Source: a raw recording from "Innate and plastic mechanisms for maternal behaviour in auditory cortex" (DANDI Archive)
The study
The authors image calcium in excitatory or inhibitory neurons of the auditory cortex of female mice while playing pure tones, pup distress calls, or calls morphed to be faster or slower. They ask how responses to pup calls depend on innate mechanisms, experience with pups and oxytocin.

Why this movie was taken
It is one of many raw recordings, not chosen for what it shows. Mouse NV84 (C57BL/6) is a pup-naive virgin female never co-housed with pups, a control for repeated exposure to calls under the microscope, on day 3 of 3 consecutive imaging days. Calls morphed in tempo (changed interval between syllables) were played; the file label includes 71b, listed as a prototypical call. Sound times are not stored. One grey panel: in vivo two-photon imaging of a calcium indicator (name not recorded) in excitatory neurons; a cell brightens as calcium rises with firing. Excerpt of raw frames 1238-1471 of 1620, 232 frames about 0.26 s apart, 0-59.14 s. A 3-frame (0.8 s) running mean and slight smoothing blur fast events; contrast is fixed; motion and bleaching are uncorrected. Scale not recorded; the view may be rotated or mirrored.

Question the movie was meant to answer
Do excitatory neurons in a naive virgin change brightness while tempo-morphed pup calls are played, and which cells, when and how often?

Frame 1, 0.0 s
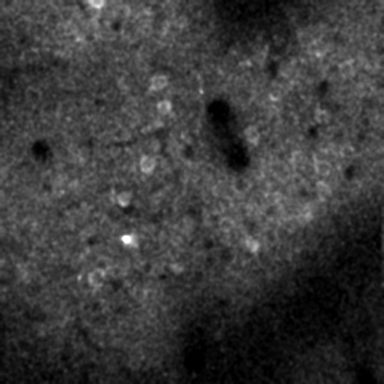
Excitatory neurons of the auditory cortex sit here in a felt of axons and dendrites, the neuropil, fed by blood vessels. When such a neuron spikes, voltage-gated channels admit calcium, which binds the indicator and brightens the cell; the signal rises quickly and usually decays over about a second or more, so it outlasts the spikes. Call-driven input reaches these cells through the thalamus and other cortical neurons, while local inhibition generally keeps firing sparse. The experiment asks whether a virgin without pup experience has neurons that respond to pup calls, and whether changing the intervals between syllables alters that response.

At this moment most neurons appear quiet or only weakly fluorescent. Several somata beside the elongated vessel show a pale cytoplasmic ring around a darker nucleus, as expected when the indicator is kept out of the nucleus and the cell is healthy. One compact body is far brighter and saturated; it could be firing, or chronically calcium-loaded or overexpressing, and one frame cannot separate these. The grainy neuropil glows diffusely. Unlabelled blood probably explains the sharp dark elongated and round profiles, and a large overlying vessel or the edge of expression the broad dark corner. Sound timing is unknown, so brightness cannot yet be tied to a call.

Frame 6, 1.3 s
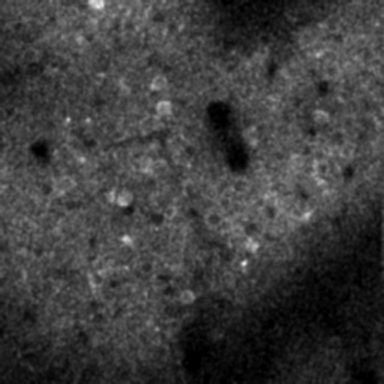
Activity in the local network rises briefly while two bright cells clear calcium. The felt of axons and dendrites, the neuropil, brightens by about 4%, which reports many processes firing or receiving input together; in mouse visual cortex such neuropil signals are shared across at least 200 µm (PMC5519560). Within that rise, the fainter member of a touching pair of somata beside a dark profile doubles its signal by 1.0 s, a soma at the edge of the broad dark region emerges by 1.3 s, and scattered puncta, perhaps boutons or cut neurites, light up. Firing in these cells and fibres is the simplest reading.

The compact bright body loses its saturation progressively, and the ringed soma left of the elongated vessel fades with it into the neuropil. Calcium being buffered and pumped out after earlier firing fits that pace.

The tissue could also have moved along the optical axis. The small dark profiles, probably unlabelled vessels, keep their contrast on average, which argues against a large shift, but a slight one could still change faint puncta. With sound times unknown, none of this can be called a response to a call.

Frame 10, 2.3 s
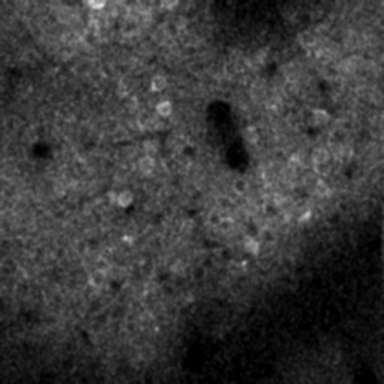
The brief rise in network activity subsides. The neuropil dims toward its earlier level by 2.3 s, and the fainter member of the pair, which doubled its signal near 1.0 s, is already back to baseline. The soma at the edge of the broad dark region fades with them, and two compact bright bodies dim together. Calcium being buffered and pumped out after a short bout of firing explains all of these at this pace. The ringed soma left of the elongated vessel stays dim, and the brighter member of the pair stays flat, so the bout involved only some of the visible cells.

A bright punctum far from these cells lights up at 1.5 s, peaks at 1.8 s and is nearly gone by 2.3 s. It is probably an axonal bouton or another piece of neurite: in calibrated boutons the calcium itself falls within about 60 ms of a spike (PMC6664352), so an event this short does not require anything to leave focus, although a one-frame movement could also produce it.

The tissue begins to slide sideways by less than a tenth of a soma width, too little to explain the selective changes. Small vessels keep their contrast, so I see no sign of a large change of optical section.

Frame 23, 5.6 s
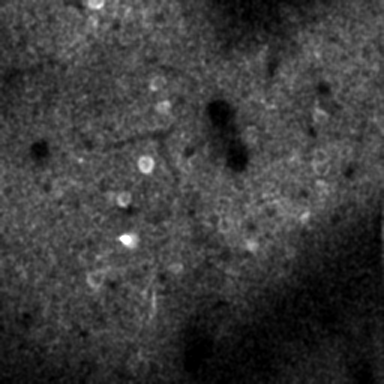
Two neighbouring excitatory neurons fire in close succession, the first clear somatic bursts of the excerpt. The brighter member of the pair rises from 3.3 s and nearly doubles its signal by 3.8 s, then falls back by about 5 s. The ringed neuron near the elongated vessel, barely above the neuropil until 3.3 s, becomes a bright cytoplasmic ring by 4.1-4.4 s, about half a second later, then dims through 4.6 and 5.1 s. The fast rise and slower decline fit short bursts of spikes that admit calcium, which is then buffered and pumped out. Other somata and the small vessels stay unchanged, so a focus shift is a weak explanation. Shared input could recruit the two cells together, as could chance.

A beaded neurite lights up at 4.4-4.9 s, probably an axon carrying spikes, as the neuropil rises by nearly 5%. From 5.1 s the compact body beyond the pair brightens sharply and is saturated by 5.6 s, revealing a wider soma-like outline, and a straight neurite appears beside the beaded one. The ringed neuron rises again, more weakly, at the same time. These rises probably reflect renewed firing in separate cells. With unknown sound times, none can be called a call response.

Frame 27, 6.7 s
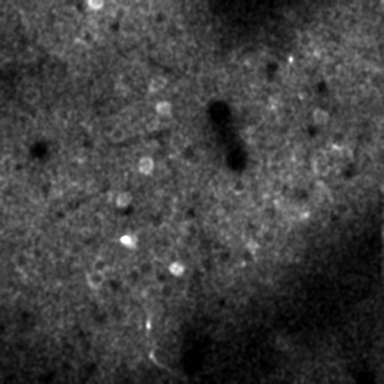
A second excitatory neuron, beyond the compact bright body, fires as activity spreads through the surrounding network. Its soma is a faint arc at 5.6-5.9 s, a rounder disc by 6.1 s, and about three times brighter above its background by 6.7 s. The neuropil brightens by about 8% over the same second, and by 13% around these cells, so many axons and dendrites probably became active together. Small vessels keep their contrast throughout, which makes calcium entry during spikes a better explanation than a new optical section.

The neurites beneath these cells fit that picture. The straight segment seen at 5.6 s fades while the beaded one, with its two bright spots and curved end, lights up again in the same place as before and peaks at 6.7 s. Neighbouring processes therefore seem to be active at different moments, probably axons of separate cells.

The ringed neuron near the vessel dims from 5.9 s, which fits calcium clearance after a weak second rise. The compact body is brightest at 5.9 s and then begins to decline, although its core stays saturated. Sound, arousal or internally generated activity could raise the network this way.

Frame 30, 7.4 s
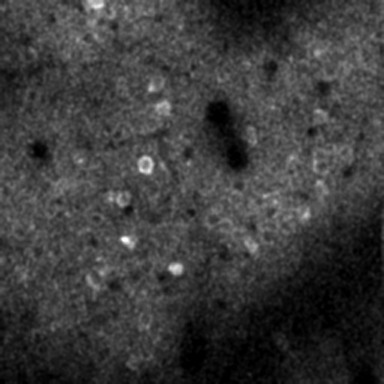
The network bout ends while the ringed neuron near the elongated vessel starts to fire again. The neuropil falls back through most of its recent rise, and the beaded neurite and a distant bright punctum fade together after 6.9 s and are lost by 7.4 s. Axons clearing calcium once their spikes stop would fade in this way, and the small vessels keep their contrast, so there is little reason to invoke a new optical section.

The ringed neuron brightens from 7.2 to 7.4 s, first in its cytoplasm, so its nucleus stands out darker. A fresh but weak calcium entry fits, because the whole soma gains signal while most neighbours do not. The fainter member of the pair brightens too, by about half, so a few cells may be firing together.

The second neuron holds its peak through 7.2 s, then loses its darker centre and dims modestly by 7.4 s, as expected once spiking stops and pumps take over. The compact body's saturated core shrinks steadily, the tail of the burst that peaked near 5.9 s. Two somata clearing while another begins shows that the cells are not locked together.

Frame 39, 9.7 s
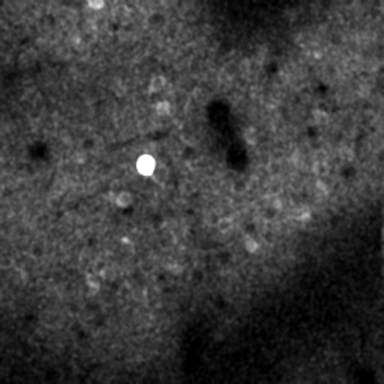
The ringed neuron near the elongated vessel fires a strong burst, the clearest activity so far. It first rises weakly, to a small peak at 7.9 s, and dims again. Its soma is still a moderately bright ring around a dark nucleus at 9.2 s, then saturates within about half a second by 9.7 s, while the neighbouring pair, the compact body and the vessels barely change. A focus shift would not flood one cell so selectively, so many closely spaced spikes probably admitted calcium faster than it could be pumped out. A thin process leaving the soma lights up by 9.7 s as well, probably a dendrite filled with calcium as spikes spread back into it. Saturation hides the nucleus and the true peak.

Before this, the second neuron and the compact body dim from 7.4 s toward baseline, apart from a slight rise of the second neuron near 9.0 s. Over about two seconds this is the pace of calcium being buffered and pumped out. Small vessels keep their contrast, so focus is not needed to explain it.

The neuropil hardly changes as the ringed neuron bursts. That suggests a drive particular to this cell rather than a wave through the local network, but a link to a call remains unknown.

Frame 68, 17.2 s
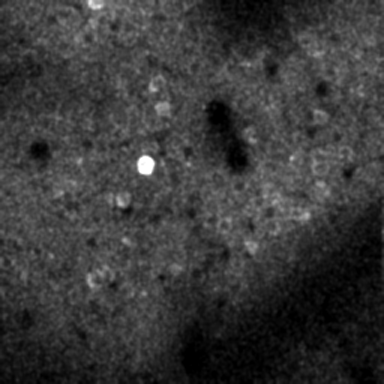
The ringed neuron near the elongated vessel completes one long calcium cycle and fires again. Its soma is saturated at 9.7, 11.0 and 12.3 s, dims by 13.3 s, returns to a ring around a dark nucleus by 14.6-15.9 s, then saturates again by 17.2 s. Continued spiking or a peak far above the display limit could explain the long plateau; buffering and pumping then clear the calcium. Its process fades within about half a second, long before the soma, as a thin dendrite with much membrane for its volume would.

Other cells fire during this plateau. A soma at the field edge flares from 10.2 s and peaks at 10.8 s, the second neuron beyond the compact body follows at 11.0-11.3 s, and the neuropil brightens by about 4% around the same moment. This looks like a brief shared episode, while the ringed neuron had started a second earlier without one.

The compact body rises from 12.5 s, peaks near 13.6 s as the ringed neuron is dimming, then declines to a faint spot by 17.2 s. So full a rise and fall make my earlier idea of chronic calcium loading less likely. Small vessels keep their contrast throughout. Repetition alone cannot link any of these bursts to calls.

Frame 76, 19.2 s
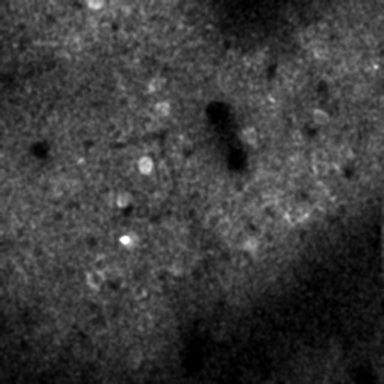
The ringed neuron near the elongated vessel stops its burst and clears calcium, while the compact body beyond the pair starts a new one. The ringed soma is still saturated at 17.4 s, shows a less saturated interior by 17.9 s, then dims more slowly through 19.2 s. Fast then slower loss fits buffering and pumping after spiking ends. It was below saturation at 15.9 s, so this plateau lasted under 2 s, against more than 3 s before, suggesting a shorter or weaker burst.

The compact body is faint until 17.9 s, brightens by 18.2-18.4 s and saturates by 18.9 s beside a dimmer, soma-sized halo. The neighbouring pair stays nearly steady and small vessels keep their contrast, which favours calcium entry over a focus shift. The neuropil rises with it by 3-4%, so this cell probably shares in a broader, modest increase of local activity.

For the second time the compact body flares as the ringed neuron dims. Two occurrences could be coincidence, and cannot show a circuit sequence or a call response.

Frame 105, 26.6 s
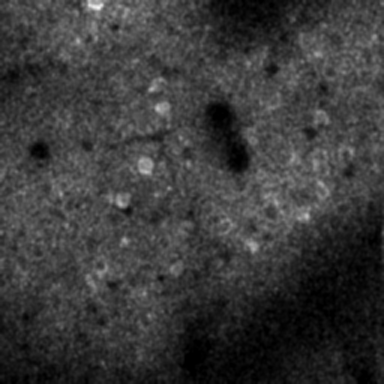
The ringed neuron near the elongated vessel finishes clearing calcium, then fires a shorter or weaker burst. Its soma dims through 21.8 s, starts to rise at 23.0 s, peaks at 23.8 s and is back near its resting ring by 25.3 s. The adjoining pair does not brighten with it, so calcium entry is likelier than a focus shift. The darker nucleus stays visible at the peak, unlike in the two saturated bursts, and the quick recovery suggests fewer spikes and less calcium to pump out.

Before that, the compact body fires again on its own. It falls from saturation after 19.2 s, is near its floor at 21.2 s, more than doubles its signal by 22.3 s, then fades to a faint spot by 25.3 s. The neuropil brightens by almost 4% as this flare begins, while the ringed neuron is at rest. The compact body thus flared with no ringed-neuron burst just before it, and gives no flare after the one at 23.8 s. Both facts weaken the alternation I noted earlier.

The second neuron and the field-edge soma stay quiet, and small vessels keep their contrast, so this stretch holds only isolated bursts. Neither neuron's timing can be tied to calls.

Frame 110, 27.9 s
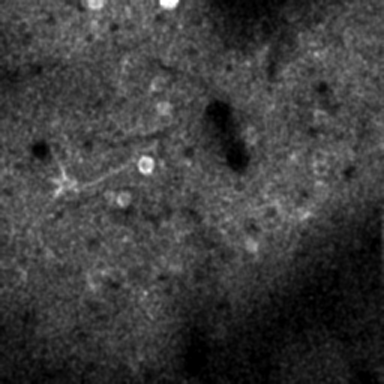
Several neurons become active within about half a second, the clearest clustered event so far. A soma at the field edge starts to rise at 27.4 s and is saturated by 27.9 s. By 27.6 s a star of thin branches lights up with a long straight process, and by 27.9 s the ringed neuron, which had dimmed to 27.4 s, flares around its dark nucleus. The neuropil on the star's side of the field brightens by about 6%. The pair does not rise, and small vessels and quiet somata keep their contrast, so neither a general brightening nor a change of optical section accounts for these selective rises.

The star is probably the branching dendrites of a neuron whose soma lies just off the plane, flooded with calcium by spikes or strong synaptic input. Its process points to the ringed soma, but it appears about one frame before that soma flares, so it could be that cell's dendrite or another neuron passing by.

The compact body stays at its faint resting spot and takes no part. Shared sound, arousal or recurrent input could recruit the other cells together, as could chance; none can be singled out.

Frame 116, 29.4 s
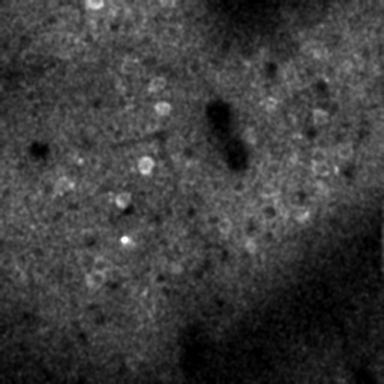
The clustered activity decays, and the compact body fires as the others clear calcium. The ringed soma peaks at 28.4 s, then dims steadily to 29.4 s. The field-edge soma falls from saturation to about a third of its peak by 28.9 s. The star of branches fades gradually after 28.2 s, over roughly a second, while its long process is lost by about 28.4 s and a blurred, soma-sized patch lingers. Calcium leaving thin dendrites faster than a larger soma just off the plane would give this order. A one-frame excursion of focus would have ended abruptly and changed the small vessels, which keep their contrast, so the dendritic calcium reading of 27.9 s is strengthened. The parallel rise of three structures remains good evidence for a brief shared activation.

The compact body is at its floor at 28.4 s, reappears faintly at 28.7 s and saturates by 29.2 s, with the pair's brighter member steady. A fresh burst of spikes explains this well. It again flares as the ringed cell dims, which partly revives the alternation, though still without proof of coupling; a delayed response to whatever drove the cluster is another possibility.

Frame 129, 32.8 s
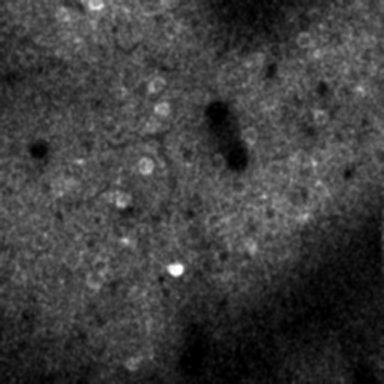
The second neuron, the soma beyond the compact body that fired near 6.7 and 11.0 s, starts its strongest burst as the two most active cells clear calcium. It sits in the same place as before, a faint patch at 29.4 s, slightly brighter by 31.2-32.3 s, then saturated by 32.8 s. So large and selective a rise in an already visible soma means rapid calcium entry, and small vessels keep their contrast. The neuropil brightens by about 4% as it fires, so it probably joins a broader rise in local activity, as at 6.7 s.

The ringed neuron fires again before this. Its cytoplasm saturates by 30.0 s around a still-visible nucleus, gets a second boost at 30.7-31.2 s, then fades to near its resting ring by 32.8 s. The compact body is already bright when that burst begins, peaks near 29.7 s and again near 31.0 s, then fades too. The field-edge soma gives a second, smaller flare at 30.2-30.7 s. The overlapping signals and shared decline of the ringed and compact cells weaken the alternation I had partly revived, and suggest instead that several cells were excited over the same two seconds. Call timing is unknown.

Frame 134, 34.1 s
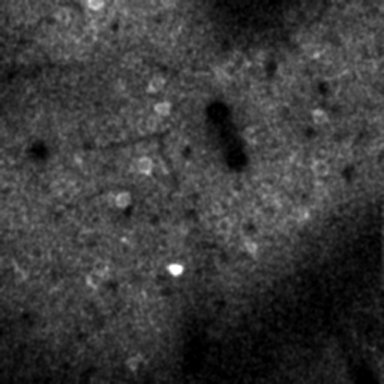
The second neuron, beyond the compact body, holds a high calcium load while other parts of the network rise more weakly around it. Its soma is saturated in every frame, with the saturated area largest around 33.0-33.3 s and smaller by 34.1 s. Continued spiking, or a peak well above the display limit, would sustain that plateau, and its late shrinkage probably marks the first clearance of calcium. The ringed neuron and the compact body do not flare with it.

The neuropil is about 4% brighter at the start of this interval and then sinks back. A soma beside the one at the field edge brightens moderately by 33.3 s, the field-edge soma rises a little, and the blurred patch where the star appeared earlier glows weakly again. A spiky tuft near the end of the elongated vessel appears faintly at 33.3 s, is clearest at 33.5-33.8 s and fades by 34.1 s, probably a neuron's edge with its dendrites taking in calcium. Small dark vessels keep their contrast, so these selective rises look more like a modest shared bout of activity than tissue sliding through focus, although a slight shift cannot be excluded for the faintest of them.

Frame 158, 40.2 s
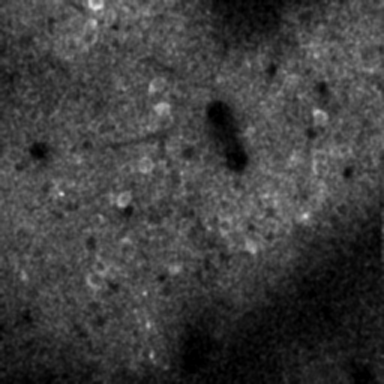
The second neuron, beyond the compact body, clears its calcium while the ringed neuron near the elongated vessel fires another burst. The first soma is still largely bright at 34.1 s, clearly dimmer by 35.1 s and a faint patch by 38.1 s, so its calcium falls over about two to three seconds. The ringed soma goes from a modest ring to near-saturation by 35.1 s, is dimmer by 36.1 s and approaches its resting level by 38.1 s. Nearby somata and vessels stay almost steady and the neuropil barely moves, so calcium entry driven in this one cell, then buffering and pumping, explains it. Its saturated phase lasts about 1 s, suggesting a fairly brief burst.

For the next four seconds the ringed neuron, the compact body and the second neuron all stay near rest. A punctum, perhaps a bouton, lights up briefly near 36.9 s and again near 39.4 s. By 40.2 s the neuropil brightens by almost 8% across the field, and the beaded neurite seen near 4.9 and 6.7 s lights up in the same place, probably an axon firing, while a faint ring emerges near the field edge. A network-wide input without strong firing in these somata fits; it cannot be tied to calls.

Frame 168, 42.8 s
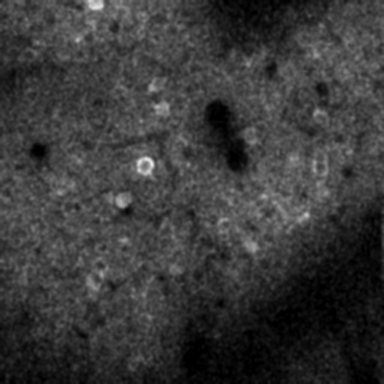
The ringed neuron near the elongated vessel fires again after roughly seven seconds of near silence. Its soma stays a faint ring through 42.5 s, then the cytoplasm brightens sharply around a darker nucleus by 42.8 s, and a short stub, probably the base of a dendrite, lights up at its edge. The neighbouring pair barely brightens, so a rush of calcium during closely spaced spikes is likelier than focus. The strong rises so far, peaking near 4.1, 9.7, 17.2, 23.8, 28.4, 30.2 and 35.1 s, with this one starting by 42.8 s, are unevenly spaced, about 2 to 8 s apart. Calls, spontaneous firing or both could produce that.

Before it, the network settles. The neuropil, raised across the field at 40.2 s, sinks back toward baseline by 42.8 s with a small second rise near 41.5 s, and the beaded neurite fades by about 41.0 s, as an axon clearing calcium would. The compact body brightens only slightly at 40.7-41.0 s, which could be a few spikes, and a nearby speck peaks around 42.0 s, perhaps a single bouton. The ringed neuron therefore starts its burst as the neuropil is falling, once more out of step with the surrounding activity.

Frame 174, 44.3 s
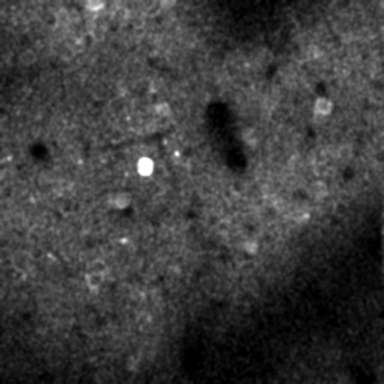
The burst beginning at 42.8 s grows into one of the strongest here: the ringed neuron near the elongated vessel saturates nearly all its soma by 43.0-43.3 s and hides its nucleus, as at 9.7 and 17.2 s. Continued spiking is probably adding calcium faster than pumps remove it, though a peak far above the display limit would also look flat. Its process brightens with it, reaching well beyond the initial stub by 43.3 s, which fits spikes spreading back into a dendrite. No neighbour joins in at first. The process then fades by 44.3 s while the soma stays saturated, as it did after the burst at 9.7 s, so a thin dendrite clearing calcium faster than the soma explains it.

By 44.3 s a different set of structures turns on. A distant soma, silent until 44.0 s, becomes a bright ring, scattered puncta light up around the ringed cell and elsewhere, the compact body starts to rise, and the neuropil brightens by about 7%, more on the side of the pair. Small vessels keep their contrast, so this is probably a sudden shared activation of cells and axons rather than a new optical section. Sound, arousal or recurrent input could each trigger it.

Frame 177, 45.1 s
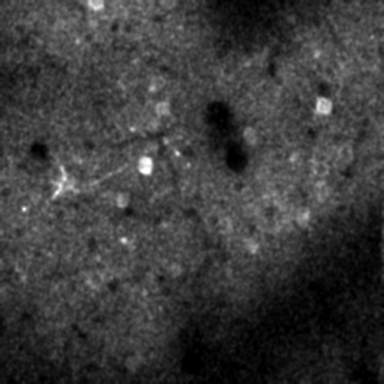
The network event unfolds while the ringed neuron near the elongated vessel begins to clear calcium. The distant soma reaches saturation at 44.8 s and is already falling by 45.1 s, the profile of a short burst. The star of branches and its long process light up again where they stood near 28 s, starting at 44.5 s and clear through 45.1 s, and the puncta near the ringed soma peak at 44.5-44.8 s and then fade. These are different sites with their own time courses, as expected of separate neurons and axons recruited by a common input. Small vessels keep their contrast, and the background does not resemble that at 28 s, so a return to one particular optical section is unlikely.

The star is therefore probably a real set of dendrites taking in calcium for the second time. Its process points toward the ringed soma but is not seen to reach it, and it lights up almost two seconds after that soma's burst began, so it probably belongs to another cell.

The ringed soma falls gradually from saturation, with a mottled interior by 44.8 s, as pumping and buffering follow the burst. The compact body nearly triples its faint signal by 44.8 s, a weak sign that it too was excited.

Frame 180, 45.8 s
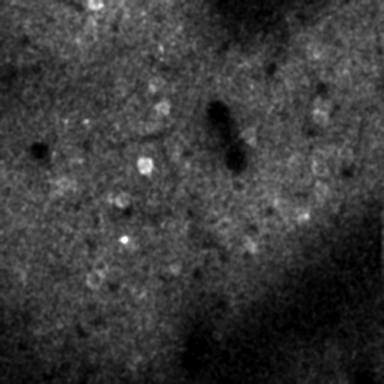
The shared activation decays while the compact body fires more strongly. The star and its long process fade from 45.3 s, the process first, and leave a blurred, soma-sized patch that lingers, as they did near 28.4 s. The distant soma dims through the same interval to about a fifth of its peak by 45.8 s. Gradual loss over roughly a second in separate cells fits calcium being buffered and pumped out, fastest from thin dendrites. The neuropil also falls back most of the way to its earlier level. Small vessels keep their contrast, so the repeated order of fading supports activity over focus.

The ringed soma loses saturation and shows a mottled interior by 45.8 s. Buffering and pumping after its strong burst explain this, and its cytoplasm and centre are now about equally bright, as in the tails of its earlier bursts.

The compact body dips slightly at 45.1 s, then brightens and reaches saturation in its core by 45.8 s. Its rise began with the network event near 44.3 s, so common drive followed by further spikes is a better explanation than alternation with the ringed neuron, which was already dimming for its own reasons.

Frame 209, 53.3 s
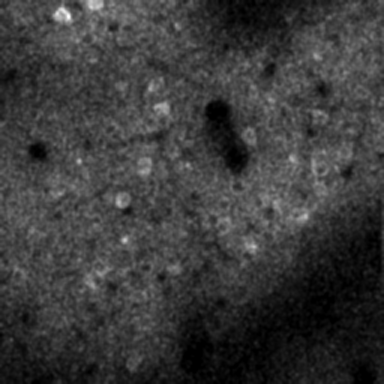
The ringed neuron near the elongated vessel fires at least twice more before returning almost to rest. Partly cleared at 45.8 s, its soma brightens again to a peak at 47.1-47.4 s, dims by 48.4 s, saturates at 49.7-49.9 s, then fades through 50.7 and 52.0 s to a faint ring at 53.3 s. The pair's brighter member and nearby vessels change far less, so fresh calcium entry before the previous load was fully pumped out fits better than focus. Two peaks less than 3 s apart show that its firing is clustered in time, which calls or spontaneous activity could produce.

The compact body sinks from 45.8 s in steps, with small rises near 47.1, 48.6 and 50.2 s before it fades. These may be a few spikes each. They show no fixed order relative to the ringed neuron's peaks, which further weakens the alternation idea.

A soma beside the field-edge cell is at baseline at 52.0 s, rises from 52.2 s and is bright at 53.3 s. The neuropil brightens by about 3% as it begins, and small vessels keep their contrast, so it has probably started its own burst during a modest rise in local activity.

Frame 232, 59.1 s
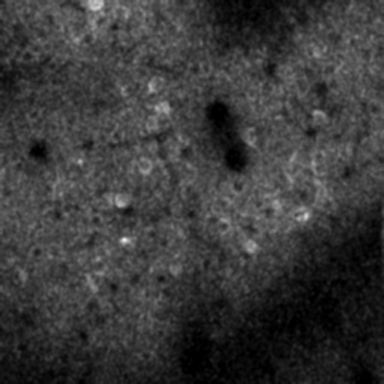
The compact body fires a strong burst and then clears its calcium, while the ringed neuron near the elongated vessel stays quiet. The body is a small dim spot through 55.3 s, saturates by about 55.8 s and peaks near 56.2 s over a wider soma-like outline, then shrinks and dims through 57.1 and 58.1 s to a small spot with a faint halo at 59.1 s. This fast rise and roughly three-second fall, with the pair's brighter member steady, fit calcium entry during spikes followed by buffering and pumping. The ringed neuron does not burst before it, so the alternation I suspected is probably coincidence. The neuropil brightens by about 4% at the same time, and a distant punctum lights up from 55.3 to 56.3 s, perhaps a bouton, so the burst falls within a wider rise in activity.

The soma beside the field-edge cell dims by 54.3 s and is nearly lost by 55.3 s, a smooth decay that completes its calcium transient.

Over this minute a few excitatory neurons fired repeatedly while most stayed flat. Several fired during brief rises of the neuropil, whereas the ringed neuron burst without regard to them. This naive cortex is active, but call responses cannot be judged without sound times.

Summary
Excitatory neurons of this auditory cortex admit calcium when they spike, then buffer and pump it out, so the indicator brightens quickly and fades over about one to three seconds. Over the minute, a few cells fired repeatedly while most visible somata stayed near baseline. The ringed neuron near the elongated vessel was the most active, peaking near 4.1, 9.7, 17.2, 23.8, 28.4, 30.2, 35.1, 43.3, 47.4 and 49.9 s, with weaker rises at 5.9 and 7.9 s. The compact body flared near 5.9, 13.6, 18.9, 22.3, 29.7-31.0, 45.8 and 56.2 s. One soma beyond it fired near 6.9, 11.2 and 33.3 s. Others fired once or twice: the pair's brighter member at 3.8 s, a field-edge soma at 10.8, 27.9 and more weakly 30.5 s, a distant soma at 44.8 s, and a soma near the field edge at 53.3 s. The neuropil rose by 3-8% in brief episodes, for instance near 6.7, 11.2, 28, 33, 40.2 and 44.5 s, and several of these cells fired during them. Small vessels kept their contrast, so large shifts of focus were not seen.

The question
The movie answers this partly. Some excitatory neurons in this naive virgin clearly change brightness, at least seven somata. The ringed neuron has ten strong rises; 9.7, 17.2 and 43.3 s show it best, against its resting ring at 59.1 s. The compact body has at least seven flares, most cleanly at 5.9 and 56.2 s, and was already bright at 0.0 s. The second neuron has three. A different recording of the same field shows the ringed neuron, the compact body, the second neuron and the field-edge soma firing again, so this is a recurring set of active cells. Whether calls or their tempo drove any rise cannot be judged without sound times and silent periods.

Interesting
1. The second neuron, the compact body, the field-edge soma and a beaded neurite tend to rise with the neuropil in one or both recordings of this field, whereas the ringed neuron does not, and its bursts come 2 to 8 s apart. The first group may share a network input, from sound or arousal, while the ringed neuron follows its own excitability or a different input. I am confident of the bursts and fairly confident of the difference, not of the cause. Aligning both to sound onsets, with silent trials and pupil tracking, would test this.

2. The branched structure lights up twice (27.6-28.2 s and 44.5-45.3 s) in the same place, each time with a somatic flare elsewhere and a neuropil rise, and its thin process fades before a soma-sized patch. Dendrites of a neuron just off the plane taking in calcium are likely; a slight movement is not excluded. A static red marker and a z-stack would settle this and show which cell owns the branches.

3. The compact body has a small bright core within a wider, soma-like outline that appears when it flares. The core could be a cytoplasmic cap, an overlying process or accumulated indicator. I am unsure. A z-stack and a calcium-insensitive marker would separate these.

